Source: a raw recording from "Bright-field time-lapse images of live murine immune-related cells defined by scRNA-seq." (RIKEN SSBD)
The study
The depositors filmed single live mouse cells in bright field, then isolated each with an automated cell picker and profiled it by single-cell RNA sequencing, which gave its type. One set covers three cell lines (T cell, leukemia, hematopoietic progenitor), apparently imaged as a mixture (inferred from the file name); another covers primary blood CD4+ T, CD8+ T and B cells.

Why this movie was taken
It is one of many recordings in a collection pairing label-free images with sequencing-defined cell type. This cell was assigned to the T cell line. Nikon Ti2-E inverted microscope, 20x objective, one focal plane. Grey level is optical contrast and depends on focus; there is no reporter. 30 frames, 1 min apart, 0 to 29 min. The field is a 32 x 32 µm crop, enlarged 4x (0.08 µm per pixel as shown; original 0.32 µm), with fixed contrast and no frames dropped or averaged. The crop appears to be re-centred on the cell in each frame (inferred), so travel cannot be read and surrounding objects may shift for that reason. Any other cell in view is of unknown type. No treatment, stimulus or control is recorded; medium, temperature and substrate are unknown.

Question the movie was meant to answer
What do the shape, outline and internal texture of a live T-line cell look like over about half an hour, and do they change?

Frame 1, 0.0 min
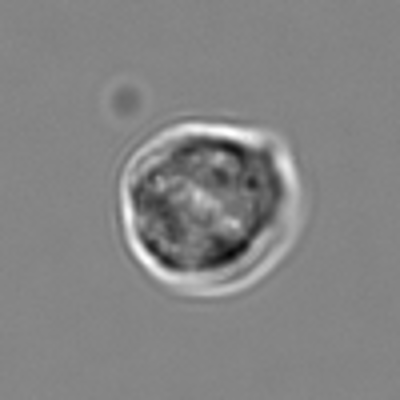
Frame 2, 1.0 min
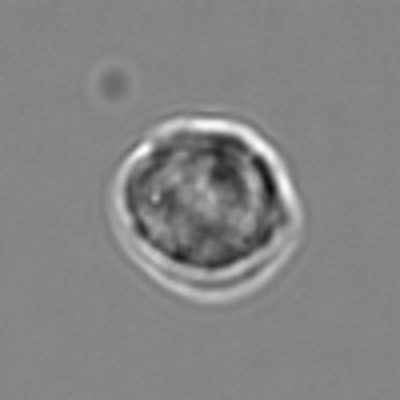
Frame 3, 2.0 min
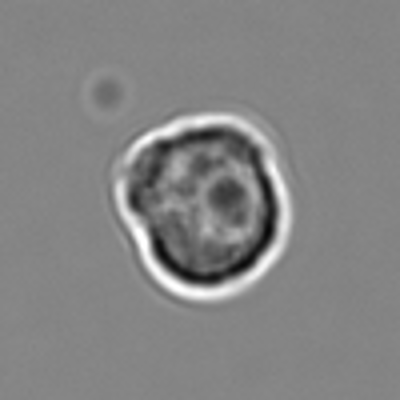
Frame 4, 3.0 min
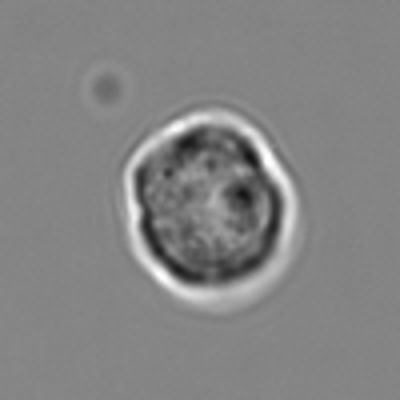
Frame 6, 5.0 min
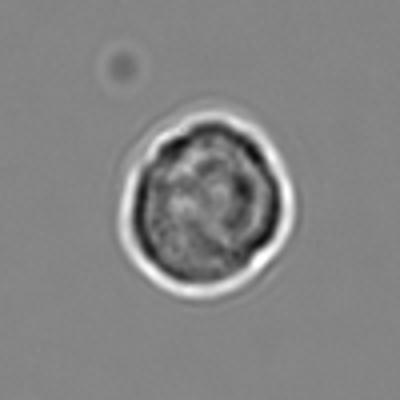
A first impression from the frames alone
A surface disturbance circles the cell in one direction for about 13 min, far faster than the interior turns. The frames show clear margins and granule-filled lobes appearing on successive sectors, clockwise in the image: lower right (0 min), bottom (1), left (2), lower left (4), upper left (5), upper right (6), right to lower right (7), lower left (8), left (9), upper left (10), upper right (11), lower right to bottom (12), lower left (13). The lower-left flank is revisited at about 4, 8 and 13 min, so one turn takes about 4-5 min. The position at 3 min is ambiguous. The internal dark body stays put from 2 to 5 min and later turns only about 15° per minute, so rigid rolling explains little. Circulating blebs ('circus movements') are established in other rounded cells. I infer a similar detach-ahead, re-form-behind cortical cycle here. Whether it is ordinary for this T-cell line is unknown, and a travelling lamella is also possible.

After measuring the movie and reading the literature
A dim edge patch seems to circle a cell
In one of the four mouse T-line cells examined, a dim patch of the cell's edge moved clockwise in all 13 successive one-minute pictures without a matching turn of the interior, but the pictures are too far apart to prove the true direction, speed or cause.

The decisive tests cannot be run on this movie. At one frame per minute the true direction and speed between pictures are unknown, and one focal plane cannot separate a bleb, a thin lamella and a wobbling tilt. What follows is about the order of sampled positions in one cell of six.

That order is real. In frames 1-14 part of the bright rim is dim or doubled, often with a clear margin or a lobe. Its direction steps clockwise in 13 of 13 intervals, on average 91° per minute. The safest stretch, frames 4-14, gives 10 of 10 steps and about 4.6 minutes per turn (steps of). None of 20,000 frame shuffles matched the best window, and sign flips of the steps gave p = 0.0005. Margin width, which is related to dimming, agrees in 11 of 13 steps.

Several results go against a simple circling wave. Edge-band brightness and the simple offset of the outline show no direction. The total is 2.2 to 3.3 turns depending on rim depth and centring. The step from frame 3 to 4 could nearly be read either way, and frames 9-10 show two disturbed sectors at once. The order is lost after frame 14.

The interior does not follow in the image plane: its weak texture correlation peaks at 9° per minute. That argues against spinning, not against rolling out of the plane.

None of five other movies repeats it clearly. One T cell hints at the opposite direction but misses significance after correction. The test found only 42% of injected waves, so this absence is weak.

Could processing have made it? Re-centred crops shift the outline, but the order mostly survives half-micrometre jitter of the centre, and the same-plate leukemia movie lacks it. Enlargement and fixed contrast should not create rotation (inference); clipping of the brightest rim was not checked. Sampling once a minute could turn a faster or reversed wave into this one.

The best explanation is a travelling edge disturbance (about 55%), with aliasing of a faster one next. Its cause is untested. The dataset record is silent. The nearest paper I opened reports a spontaneous rotation pattern in Dictyostelium, including round vegetative cells, with periods of 2.5-3.5 minutes. What is left as new is one instance in a mouse T-line cell. Filming at a few seconds per frame would settle direction and speed.

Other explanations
1. A faster wave seen through aliasing, e.g. about 270°/min anticlockwise (80 s per turn, about 35 µm/min) or about 450°/min clockwise. The sampling cannot exclude it; curvature waves near 35 µm/min exist in non-adherent Dictyostelium. Against: a fast wave would have to keep time well. About 20%; it would still be a circling wave, with another speed or direction.
2. Independent blebs that happen to fall in order. For: two sectors at once in frames 9-10, two measures null, no repeat in 5 movies. Against: 0 of 20,000 shuffles, sign-flip p = 0.0005. About 10%, allowing for selection.
3. Wobble of a tilted body, taking each edge out of focus in turn. For: the signal is mainly rim brightness, which depends on focus. Against: separate lobes and double rims. Untested without 3D. About 10%.
4. Rigid spinning. Against: interior peak at +9°/min, not +84°; rolling out of the plane was not tested. About 3%.
5. Instrument, cropping or segmentation artefact. Against: mostly survives centre jitter without edge detection; absent in the same-plate leukemia movie. About 2%.

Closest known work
Nearest: PMC2581918 (opened, passages). Freely moving Dictyostelium, including round vegetative cells, show a spontaneous 'rotation' pattern, pseudopodia propagating laterally; rotation and oscillation periods 2.5-3.5 min. Same: unprompted circling of edge activity, similar period if ours is not aliased. Differs: amoeba; outline amplitude rather than rim contrast. Left as new: one instance in a mouse T-line cell.
PMC3305346 (opened, passages): curvature waves of about 35 µm/min in non-adherent Dictyostelium, absent in non-adherent myosin II null cells. Differs: front to back, faster.
PMC3914813 (opened, passages): model paper; cites lateral waves around the circumference of a variety of spreading cells (Doebereiner 2006, not read) and a wave of high actin density circling the periphery (Asano 2009, PMC2714956, could not be opened).
PMC5762918 (abstract only): stimulation-dependent fast cortical travelling waves in immune cells.
PMC7028084 (opened, passages): Arp3-depleted primary T cells round up and bleb; no circling in the passages read.
PMC3542403 (wave review): could not be opened.
Circus movements of rounded cells: established knowledge; two targeted searches returned no paper on them.

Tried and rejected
- Clear-margin width fails in movies focused differently, where the rim is dark or faint, so rim brightness became the main measure, although it depends on focus.
- First harmonic of radius and edge-band brightness: no direction.
- Continuation into frames 15-30: not supported, though frames 28-30 look clockwise (phases 301, 331, 48°).
- In-plane spinning: rejected. Anticlockwise turning in plate11_89: not significant after correction.
- Not done: tracking the dark body separately (the first reader's 15°/min is unchecked); clipping of the brightest rim pixels.
- The first statistics run printed nothing and was repeated as a check. One search was refused, none being left.

